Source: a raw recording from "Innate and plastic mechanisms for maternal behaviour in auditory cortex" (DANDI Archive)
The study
Mouse pups away from the nest emit ultrasonic distress calls, and virgin females can learn to retrieve them while co-housed with a mother and litter. The authors imaged calcium in excitatory or inhibitory neurons of the auditory cortex of female mice during pure tones, recorded pup calls and calls morphed in tempo, asking how much cortical sensitivity to calls is innate and how experience and oxytocin shape it.

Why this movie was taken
It is one of many recordings made to compare responses across mice, cell types and sounds; it was not chosen for what it shows and may be uneventful. Mouse EV31 (C57BL/6) is a pup-experienced, co-housed virgin female; left auditory cortex, in vivo. Two-photon imaging of a calcium indicator (type not recorded) in inhibitory neurons; a cell brightens as calcium rises with firing. Prototypical calls (the most common interval between syllables) were played, but sound times are not stored. One grey panel, 230 frames about 0.26 s apart, 0 to 58.62 s, cut from raw frames 839-1072 of 1220. A centred 5-frame running mean (1.3 s) and 1.1 px smoothing blur fast changes; fine flickering grain is photon noise. Fixed contrast, gamma 0.85, enlarged 1.5-fold; no motion or bleaching correction; scale unknown; the picture may be rotated or mirrored.

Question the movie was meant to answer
Do inhibitory neurons in an experienced female's auditory cortex change their calcium signal while prototypical pup calls are played, and if so which cells and when?

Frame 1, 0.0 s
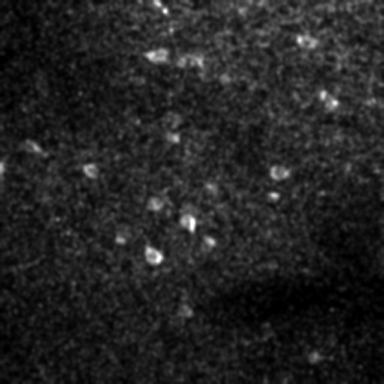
The inhibitory (GABA-releasing) neurons of this female's left auditory cortex restrain and time the firing of the excitatory cells around them. They are a minority of cortical neurons, which fits the roughly twenty scattered somata here, separated by dim neuropil where unlabelled excitatory cells presumably lie. When an interneuron fires, calcium enters through voltage-gated channels and the indicator brightens within a fraction of a second, then fades more slowly as calcium is pumped out. Work in other mice suggests that co-housing with pups, aided by oxytocin, can rebalance inhibition and excitation evoked by calls; this recording probes whether interneurons respond to calls at the common tempo.

At the start, several cells show bright cytoplasm around a darker nucleus, as in the large soma of the central cluster and the rounded one beside it toward the middle of the close-up. This nuclear exclusion is typical of healthy indicator-expressing neurons. A few short bright segments are probably dendrites or cells only partly in the focal plane, and the dark band is probably the shadow of a surface vessel. Brightness differences mix expression, depth and calcium, so one frame cannot show which cells are firing; these levels serve as a provisional reference, not a proven resting state.

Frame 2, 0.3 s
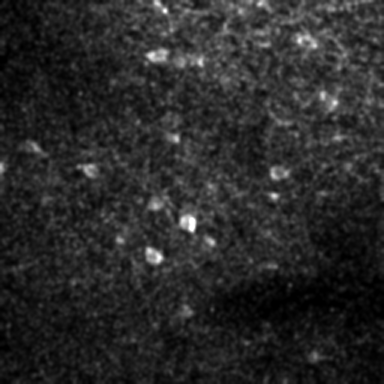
Calcium is probably rising across the fine processes of the inhibitory network, because the diffuse neuropil signal climbs by nearly a fifth over the whole field within a quarter second. The large soma of the central cluster fills in and brightens at the same time. Curved strands, probably dendrites or axons, stand out among the upper cells, including an arc above the ring-shaped soma, and a short process extends from the rounded cell on the far side of the central cluster. A volley of firing, driven by sound, arousal or spontaneous activity, could load many neurites with calcium while recruiting only some somata.

The ring-shaped soma barely changes, and a few faint cells dim, including the halo beside the small cell in the cluster. Calcium clearance is unlikely to dim cells this fast, especially as the running mean shares four of five raw frames, so a small shift of the tissue probably contributes. Neither explanation can be excluded from one step. The central soma is a candidate responder, until its brightening proves to outlast the neuropil and decay like a calcium transient.

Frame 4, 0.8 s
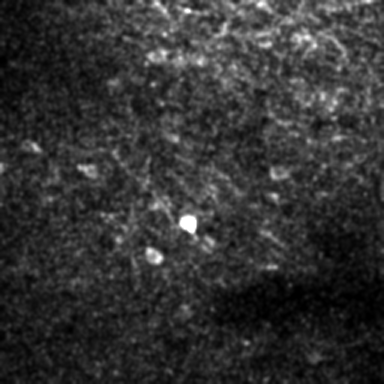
The large interneuron of the central cluster is probably firing a strong burst, with calcium filling its soma and spreading into its dendrites. Its soma brightens in both steps until the dark nucleus is lost in a uniformly bright disc, now at the display's ceiling. A long thin process also emerges, running from the soma past its dimmer neighbour toward the small cells on the far side, as expected if calcium is rising throughout the cell. The rounded interneuron beside it hardly changes, so the rise is not shared by the whole cluster.

The neuropil joins in: its signal now stands about half above its resting level, with sharp strands around the bright soma and among the upper cells. Many neurites probably carry calcium, although even the vessel shadow brightens, so part of the glow is out-of-focus light. Some movement remains likely, because the upper pair blurs and the dim neighbour fades, and the running mean may stretch one abrupt jump into this ramp. The central cell is now a stronger candidate, but only its decay, and a link to call times, would make this a call response.

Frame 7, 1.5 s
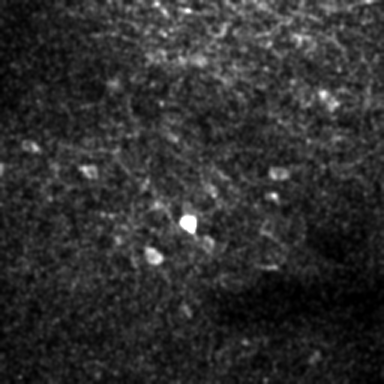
The large interneuron of the central cluster probably still holds raised calcium, because its soma stays at the display ceiling while the neuropil signal peaks near 1.0 s and has lost about a third of its rise by now. Thin processes have little volume for their surface and clear calcium quickly, so a neuropil volley fading before a soma fits a shared burst that was strongest in this cell. Its own long process dims with the other strands but still joins the soma, which supports calcium having spread into a dendrite. Saturation hides whether the somatic calcium is still climbing or already falling.

Some refocusing accompanies this. The ring-shaped soma regains a closed rim without becoming brighter, and the dim neighbour looks like a rounded cell again. The upper pair sharpens and brightens, mostly in the last step, as does the small cell beside the ring-shaped soma. Refocusing could do this, so neither is yet a convincing responder.

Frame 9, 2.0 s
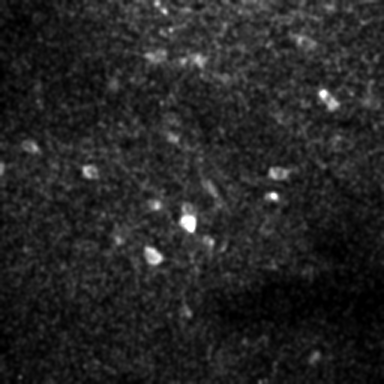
The large interneuron of the central cluster probably still carries raised calcium, but its signal may be starting to fall. Most of its soma stays at the display ceiling while the upper margin dims slightly in the last step, which could be calcium being pumped out or a change in the part of the cell being sampled. It still lacks the dark nucleus seen at the start, so the case for real firing holds. The neuropil has meanwhile returned almost to its resting level, so the soma outlasts the volley around it.

The tissue also shifts slightly sideways in these steps, by less than a tenth of a soma's width, so some refocusing is likely. A small ringed cell emerges against the bright soma, and a blurred patch nearby resolves into a spindle-shaped body, perhaps a bipolar interneuron or a thick dendrite. The upper pair and the small cell beside the ring-shaped soma brighten steadily, while the ring-shaped soma changes little. Those two could be firing, slightly later than the neuropil, but refocusing remains possible unless they keep rising once the picture steadies.

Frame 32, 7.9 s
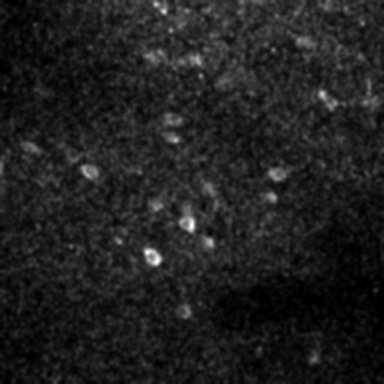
The large interneuron of the central cluster has probably finished clearing the calcium from its early burst. Its soma drops from the display ceiling within about a second, regains a dark nucleus by 3.1 s, then stays at a lower, fairly steady level through 7.9 s. The rounded cell nearby stays bright throughout, so the whole cluster did not simply lose focus. A rise and fall over a few seconds fits a calcium transient in this one cell, although its peak was clipped and depth still contributes. Without sound times, it cannot be tied to a call.

The upper pair proves to be one elongated soma, and it becomes a second candidate. It rises about twofold between 5.1 and 6.1 s and falls over the next second or so with its outline unchanged, while the ring-shaped soma and its small neighbour stay level. Calcium in this cell explains that better than a new depth, although a branching process beside it had faded just before, so the plane did shift a little. The small cell beside the ring-shaped soma stays bright until 4.1 s, then dims as that soma loses its visible process and shows a closed rim, so refocusing may suffice there. The "spindle-shaped body" also changes shape, so calling it a bipolar interneuron was premature.

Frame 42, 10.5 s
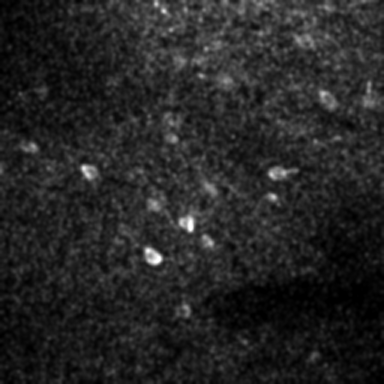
The tissue is probably shifting through the focal plane again, but one interneuron shows a brief rise of its own. The small cell on the cluster's far side nearly doubles between 7.9 and 9.0 s and is back near its starting level by 10.2 s, while the ring-shaped soma and the isolated soma across the cluster change little up to its peak. A short burst would fit. The tissue slides sideways and back at the same time, however, and this cell's brightness tends to follow such displacement, so it remains a weak candidate.

Several widely spaced somata sharpen or brighten together from about 9.7 s, including the two brightest cells of the central cluster and the ring-shaped soma, whose short process, probably a proximal dendrite, is clearest at 10.5 s. Over the same interval the faint cells nearer the upper edge fade. Calls could recruit many interneurons at once, but such mixed changes with altered outlines fit a new depth better. The elongated upper soma resolves into a rim around a darker centre, its excluded nucleus. One central soma's dark nucleus also shrinks during this shift, so the earlier inference from nuclear filling to firing needs more caution.

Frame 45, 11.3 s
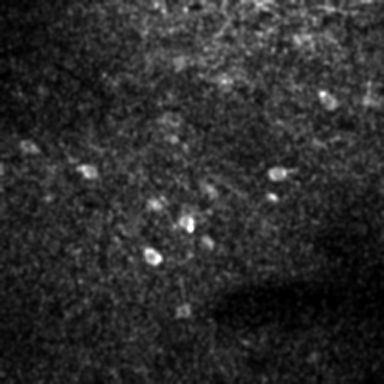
Calcium is probably rising across the neuropil and in several interneurons at once. The diffuse signal climbs about 30% over the whole field by 11.3 s, and fine strands, probably dendrites or axons, brighten toward the upper edge. The strand pattern resembles that of the first second, as if the same processes were active again or the same depth were revisited. The tissue moves sideways very little during the climb, and far more soma area brightens than dims, which favours activity over a simple change of depth. Calls, a brief movement or a change of arousal could each recruit such a volley.

The ring-shaped soma, a dimmer cluster cell and the isolated soma across the cluster all gain signal. Some outlines do change: the ring-shaped soma looks rounder as its proximal process fades, and a thin vertical process appears above the ring-like cell beyond the central cluster. A small depth change therefore probably adds to the rise. The central soma flagged at 10.5 s hardly climbs further. The small cell beside the ring-shaped soma brightens steadily and becomes more compact, and it remains a candidate worth following.

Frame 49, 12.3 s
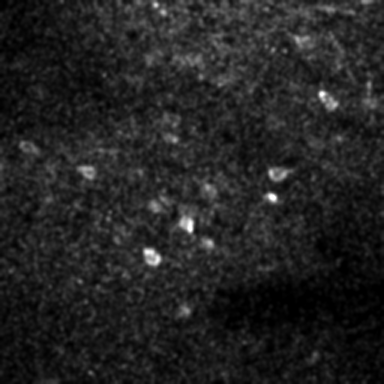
The neuropil is probably clearing its calcium while two interneurons are still rising. The diffuse signal and many fine strands near the upper edge fall almost to their resting level by 12.3 s, as does the thin process above the cell beyond the cluster. The upper elongated cell keeps brightening through this fall, strongest at its two ends, and the small cell beside the ring-shaped soma brightens and broadens fairly steadily toward the display ceiling. A soma peaking about a second after the neuropil would fit calcium building up and clearing more slowly in a cell body, or a later input to these cells.

The tissue also slides sideways by a fraction of a soma's width, so refocusing contributes. The ring-shaped soma peaks near 11.8 s with its dark nucleus distinct, then dims as its upper rim thins, and the isolated soma across the cluster hollows. Focus moving toward the middle of the small cell would also enlarge and brighten it. Its rise, shared with the elongated cell rather than with its close neighbour, strengthens it modestly as a firing candidate.

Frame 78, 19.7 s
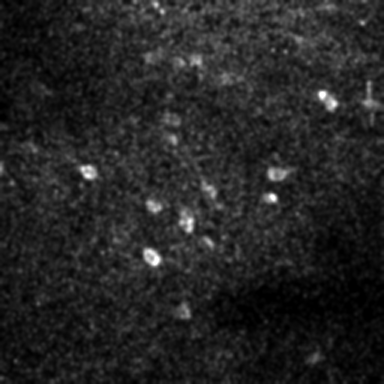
Two interneurons brighten briefly and separately, though movement makes each uncertain. A small cell at the cluster's edge, nearly dark at 14.8 s, flashes to a clear bright body at 16.4 s and fades again by 18.4 s, while the rounded cell beside it stays steady. A short burst would fit this rise and fall well. The large central soma opens into a ring around its nucleus at the same moment, so a small depth shift cannot be excluded.

The upper elongated interneuron then shows the sharper change. It dims by 13.6 s, shows a thin closed rim around its nucleus at 17.2 s, nearly vanishes at 18.4 s, then returns by 19.7 s with two intensely bright ends. Firing could produce so quick a rise, but calcium clearance would not erase the rim beforehand. As it returns, a faint soma near the upper edge fades and a thin process, probably a dendrite, appears beside a cluster cell, so tissue movement probably contributes. Its decay in a steady plane would be the better test.

The small cell beside the ring-shaped soma dims to a low near 18.4 s and partly recovers, and the isolated soma across the cluster brightens with a clear nucleus. The ring-shaped soma changes little, arguing against a strong calcium rise shared by every interneuron.

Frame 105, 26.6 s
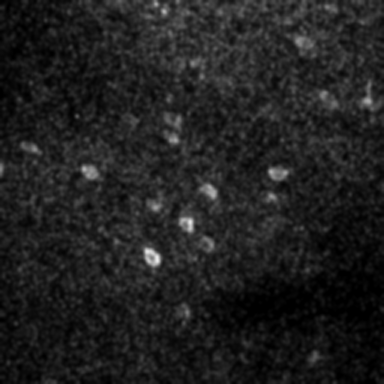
The upper elongated interneuron now provides the decay that was missing, which makes a calcium transient more plausible. It stays bright through 21.0 s, falls sharply by 22.0 s while keeping its elongated outline, then dims more gradually. The ring-shaped soma and its proximal process change little during that fall, so a large shift in depth is less likely there. A burst followed by calcium clearance fits, although the rim's disappearance before the rise still leaves movement as a contributor. One cell of the neighbouring pair near the upper edge nearly doubles by about 21.2 s and fades over the next few seconds, so it is a second, later candidate.

The plane probably shifts later, between 24.3 and 26.6 s: the ring-shaped soma loses its process, a rounded soma emerges near the upper edge as other faint cells there fade, and a small cluster cell opens into a ring around its nucleus. The small cell beside the ring-shaped soma dims unevenly, with a partial rebound at 24.3 s, so its drop is not a clean calcium decay. Without sound times, a call response remains unproven.

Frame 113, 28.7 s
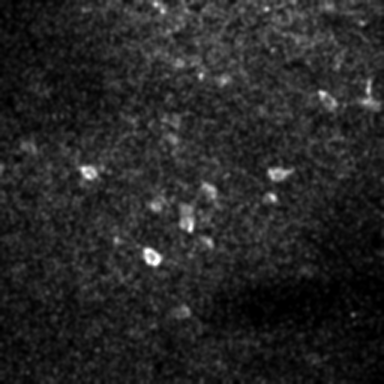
Several interneurons brighten together, probably in part from a shared rise in calcium. The ring-shaped soma dims until 27.4 s, then gains more than half again by 28.7 s as its proximal process returns. The isolated soma across the cluster, the upper elongated cell, the brightest cluster cell and the small cell beside the ring-shaped soma all rise in the same second. The neuropil signal climbs by about 10%, with strands brightening toward the upper edge. The tissue hardly moves sideways from 27.9 s, which leaves firing as a good explanation; calls, movement or arousal could all supply the common drive.

Depth still contributes. The rounded soma that had emerged near the upper edge fades, and a cluster cell loses its ring. These losses are smaller than the gains elsewhere. A faint body lights up against the large central soma at 28.7 s and is still rising, so it may be a separate neighbour beginning to fire.

The upper elongated interneuron regains a bright rim around its nucleus. Whether these cells now fall together, with their outlines unchanged, would be the best test.

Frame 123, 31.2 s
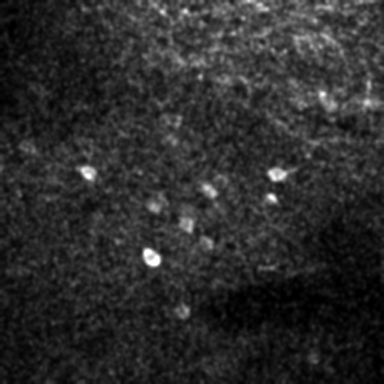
Interneurons show two waves of raised calcium, the second arriving with a strong neuropil volley. In the first, the faint body against the large central soma brightens about sixfold above its low at 27.4 s, peaks at 29.4 s and is largely gone by 30.7 s. A faint soma near the upper edge follows the same course, while the ring-shaped soma stays nearly steady. Brief bursts in these two cells fit best, though a small shift is possible. The isolated soma across the cluster falls more slowly from its peak.

Between 30.7 and 31.2 s, fine strands and diffuse neuropil brighten sharply toward the upper edge and more weakly across the whole field. The ring-shaped soma gains signal with its small neighbour, filling its dark nucleus while keeping its outline and proximal process. That combination favours calcium entry over a new slice. A new slice would have to brighten the soma without redrawing it. The tissue does slide sideways slightly at the onset, a few percent of a soma's width. A body movement may therefore accompany the volley, and it could explain why the upper elongated soma briefly blurs. How the somata decay would be the better test.

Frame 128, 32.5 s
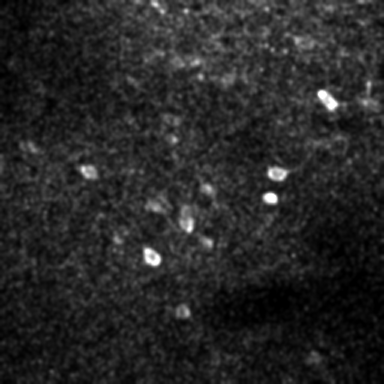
A volley shared by several interneurons is probably running its course: the neuropil peaks first, then the ring-shaped soma, then two neighbours. The diffuse signal peaks near 31.7 s at about 40% above rest and loses most of its rise by 32.5 s. The ring-shaped soma peaks at almost twice its earlier level near 31.7 s and declines only slowly, so it outlasts the neuropil. The upper elongated interneuron climbs from a faint blur to the display ceiling, and the small cell beside the ring-shaped soma reaches it too, both more than doubling by 32.5 s.

Calcium entry explains this better than refocusing. Through the climb, the ring-shaped soma keeps its place and its proximal process, and the branching process beside the elongated cell stays visible. Other cells, such as the brightest cluster cell, hold nearly steady, so this is a subset rather than a response of every interneuron. The isolated soma dims. Running recruits several classes of cortical interneuron in mouse visual cortex (PMC5030095), so movement could drive this as well as sound. The running mean smears the order by about a second; decay in a steady plane remains the test.

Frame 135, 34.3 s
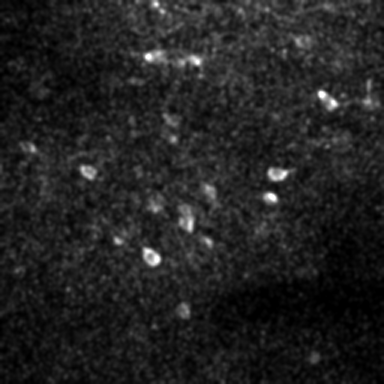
Interneurons recruited at 32 s now clear their calcium, in the steadiest stretch since the volley. The upper elongated cell and the small cell beside the ring-shaped soma fall gradually from the display ceiling, and the ring-shaped soma declines with them. All three dim to between half and four fifths of their peaks over about two seconds. Their outlines hold apart from the narrowing expected as saturated edges recede, the ring-shaped soma keeps its closed lower rim and process, and the tissue moves sideways very little. A rise within about a second followed by a slower fall in place is what calcium entry and clearance should look like, so these are strong activity candidates.

Two neighbouring interneurons near the upper edge raise their signal next, mainly between 33.0 and 33.8 s, and hold through 34.3 s, brightest at one small spot on each cell. Nearby GABAergic cells can be recruited together by common input, and the near absence of movement favours firing. Their delay of about two seconds after the neuropil suggests a separate drive, perhaps a second input or release from inhibition. A faint soma just beyond them fades at the same time, so a little refocusing cannot be excluded.

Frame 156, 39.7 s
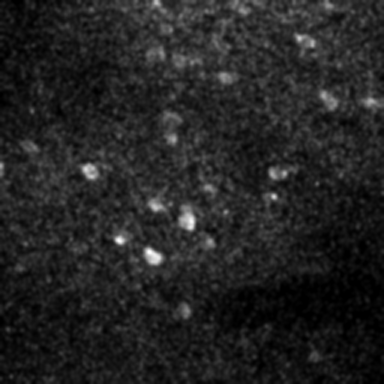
The two neighbouring interneurons near the upper edge lose their signal at different times, which fits separate calcium clearance only in part. One fades mostly by 36.1 s, while the other keeps rising to about 35.6 s before fading by 36.9 s, so they do not share one burst throughout. The ring-shaped soma keeps its proximal process through 36.1 s. The tissue slides sideways from 35 s, however, and their bright spots spread into diffuse outlines, so their decay is not measured in a steady plane.

The plane then moves further, most abruptly near 39 s. The ring-shaped soma's upper rim opens and it dims with its small neighbour, while two somata sharpen near the upper edge from 38.9 s and the brightest cluster cell loses its dark nucleus by 37.9 s. The branching body beside the elongated cell brightens about twofold near 37.6 s and fades within two seconds. A small cell at the cluster's edge rises abruptly near 38.9 s and stays bright. Firing could contribute to these rises, but cells appearing and fading elsewhere favour refocusing.

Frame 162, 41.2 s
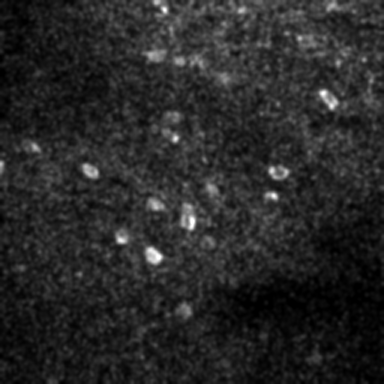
The interneurons are probably carried back through the focal plane, so most of their changes reflect new slices rather than a shared burst. The ring-shaped soma loses its proximal process by about 40.4 s, then closes its upper rim around a distinct dark nucleus by 41.2 s. A bright central-cluster soma also regains its dark nucleus. Meanwhile, a soma near the upper edge fades, and the bright horizontal segment beside the elongated cell gives way to a thin vertical process, probably a dendrite.

The upper elongated interneuron dims slightly, forms a thin rim by 40.7 s, then brightens sharply into a closed outline by 41.2 s. The small cell beside the ring-shaped soma dims until 40.2 s and then brightens and broadens. Calcium entry could add to both rises, but their timing with the redrawn outlines favours refocusing. The far-side cluster cell noted at 39.7 s dims by about 40.4 s and returns rounder, weakening its abrupt rise as evidence of firing.

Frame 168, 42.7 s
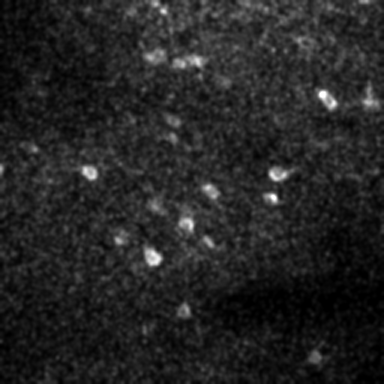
The neuropil brightens and fades once more while the tissue slides back from its displaced position, so activity and refocusing overlap. The diffuse signal peaks near 41.7 s at about 28% above rest and has lost most of its rise by 42.7 s. The ring-shaped soma and the upper elongated cell peak near 42.2 s, half a second later, and then begin to fall. A shared volley could do this, with calls, movement or arousal as the drive. Because the tissue moves sideways during this interval, the size of each cell's rise is not reliable.

Several outlines change as the plane returns. The ring-shaped soma regains its proximal process by 42.2 s, a faint body near the lower edge sharpens, and a blurred central-cluster soma resolves into a compact cell by 42.0 s. A neighbouring cluster soma fades from 42.2 s together with a fine strand that runs toward it, possibly its dendrite. Two adjacent bodies near the upper edge brighten by about 42.0 s and largely hold, either from shared firing or from refocusing. Beside the elongated cell, the horizontal segment rejoins the vertical process, so the two are probably parts of one branching structure.

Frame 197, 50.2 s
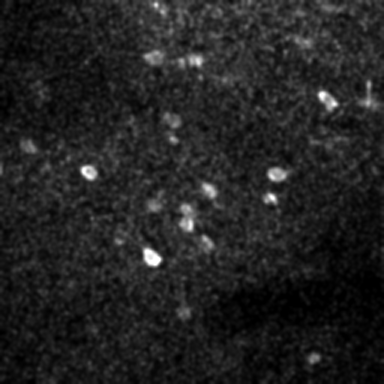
A shared burst of firing probably explains a brightening of many interneurons between 47.6 and 49.7 s. The upper elongated cell and the ring-shaped soma nearly double, and the isolated soma, the brightest cluster cell and one upper-edge cell also rise, while the neuropil gains about 12%. The small cell beside the ring-shaped soma dips first and then joins. A neighbour pressed against the large central soma flares to more than twice its level by 49.7 s. Hardly any cell dims, and the tissue moves sideways very little until 49.7 s, so a new depth is a poor explanation. The ring-shaped soma's process shortens as the soma brightens, so a slight depth change probably still occurs. Calls, movement or arousal could supply the common drive.

By 50.2 s the elongated cell has lost about a quarter of its signal and the central neighbour about a third, as the tissue begins to slide. The brightest cluster cell stays bright with its nucleus mostly filled, making it worth following.

Earlier, the elongated cell dims to a low around 45.6–46.6 s, but the ring-shaped soma dims too and its process nearly disappears by 45.3 s, so this is not clean calcium clearance.

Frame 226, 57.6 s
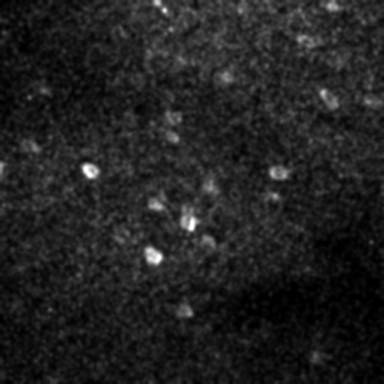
Interneurons first lose the signal they raised together near 49 s, then pass through a real change of depth. By 51.2 s the upper elongated cell, the ring-shaped soma and the neighbour of the large central soma have all fallen close to their earlier levels, and the brightest cluster cell, flagged at 50.2 s, dims as its nucleus darkens. Calcium clearance fits such a joint fall. The ring-shaped soma's upper rim thins and the tissue slides slightly at the same moment, so the decay is not measured in a steady plane.

The later change falls between 53.8 and 57.6 s. The upper elongated cell drops and nearly vanishes, the pair near the upper edge fades, and the ring-shaped soma then dims and loses its long process. After about 56.8 s the tissue slides abruptly sideways. By 57.6 s, the elongated cell is back as a thin rim around its nucleus, the ring-shaped soma's rim closes, and a different soma emerges near the upper edge, which points to refocusing.

The small cell beside the ring-shaped soma stays dim, and a central cluster cell brightens. Either could involve calcium, but the plane is unsteady. Without sound times, call responses remain unproven, not ruled out.

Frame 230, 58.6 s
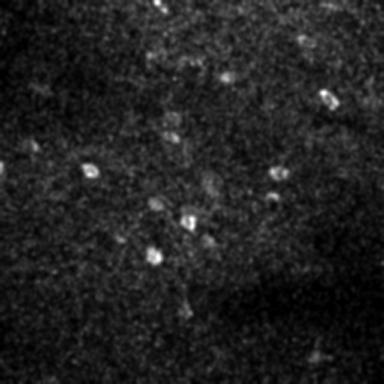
The interneurons are probably still settling into a slightly different depth as the recording ends, with no clean calcium transient. One dimmer central-cluster cell loses signal steadily while a fine strand beside it, probably a neurite, is clearest at 57.9 s and then fades. The soma below the cluster narrows and shows a thin upward process by 58.4 s. The ring-shaped soma's nucleus becomes more distinct, its small neighbour thins into a crescent, and strands sharpen toward the upper edge as a soma there fades and another brightens. Calcium clearance could dim the cluster cell, but would not redraw the others.

The upper elongated interneuron brightens steadily around its dark nucleus. Calcium entry could contribute, yet the horizontal segment beside it disappears, so refocusing may suffice.

Overall, the best activity candidates are the early central-cluster rise, the ring-shaped soma, elongated cell and small cell at 31–34 s, and the shared rise at 48–50 s. None can be tied to calls without sound times, and movement could hide smaller responses.

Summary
GABA-releasing interneurons restrain and time the firing of their excitatory neighbours. When they spike, calcium enters, the indicator brightens quickly, and the signal falls more slowly as calcium is cleared. About twenty scattered somata are visible, several with the indicator excluded from the nucleus, in dim neuropil.

The neuropil brightens across the field four times, peaking near 1.0, 11.3, 31.7 and 41.7 s at about 58, 31, 43 and 28% above rest, each time for one to two seconds. In each case the upper elongated interneuron peaks about 0.5–1.3 s later. The clearest sequence is at 31–34 s: the ring-shaped soma, the elongated cell and the small cell beside the ring-shaped soma about double or more, then dim while outlines and processes largely stay in place. A second shared rise, at 48–50 s, involves many somata with little neuropil. Single cells also rise alone, notably a large central-cluster interneuron at 0.3–3.1 s. Tissue movement is real too: sideways shifts reach about a tenth of a soma's width in the first seconds, near 41 s and at the end, and rims and processes change then.

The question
Yes, some interneurons very probably change their calcium signal, but whether calls caused it is not answered, since sound times are missing. The best evidence is the ring-shaped soma, elongated cell and small cell at 31–34 s, because they rise within about a second and fall more slowly while the tissue is nearly still. The shared rise at 48–50 s and the central-cluster cell are next; the central cell's peak is clipped and the tissue moved. Other rises, such as those near 39–42 s, cannot be separated from shifts in depth. Averaging over 1.3 s may hide brief responses.

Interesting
1. Recurring neuropil volleys. The gaps between the four are about 10, 20 and 10 s, and the strands lit at 1.0, 11.3 and 31.7 s resemble one another. Regular sounds could do this, but four events are too few, and two other recordings from this female show similar episodes at irregular times. Confidence in activity is moderate, in any sound link low. Sound timestamps and silent trials would test it.

2. Activity that travels with movement. Small tissue shifts accompany several volleys. Mice make brief whisker and body twitches spontaneously or after sounds, and these modulate some auditory cortical neurons (PMC13326863); cholinergic and noradrenergic axons also track arousal and movement (PMC10238096). A shared arousal drive is therefore a reasonable guess. Video of the face, body and pupil with a calcium-independent red label would separate it from sound and from depth.

3. Cells with their own timing. The elongated and small cells tend to lag the neuropil, a pair near the upper edge rises later still at 33–36 s, and the central cell's early burst is not shared by its rounded neighbour. They may belong to different subtypes or receive different inputs. Confidence is low to moderate. Staining for parvalbumin, somatostatin and VIP after imaging would test it.

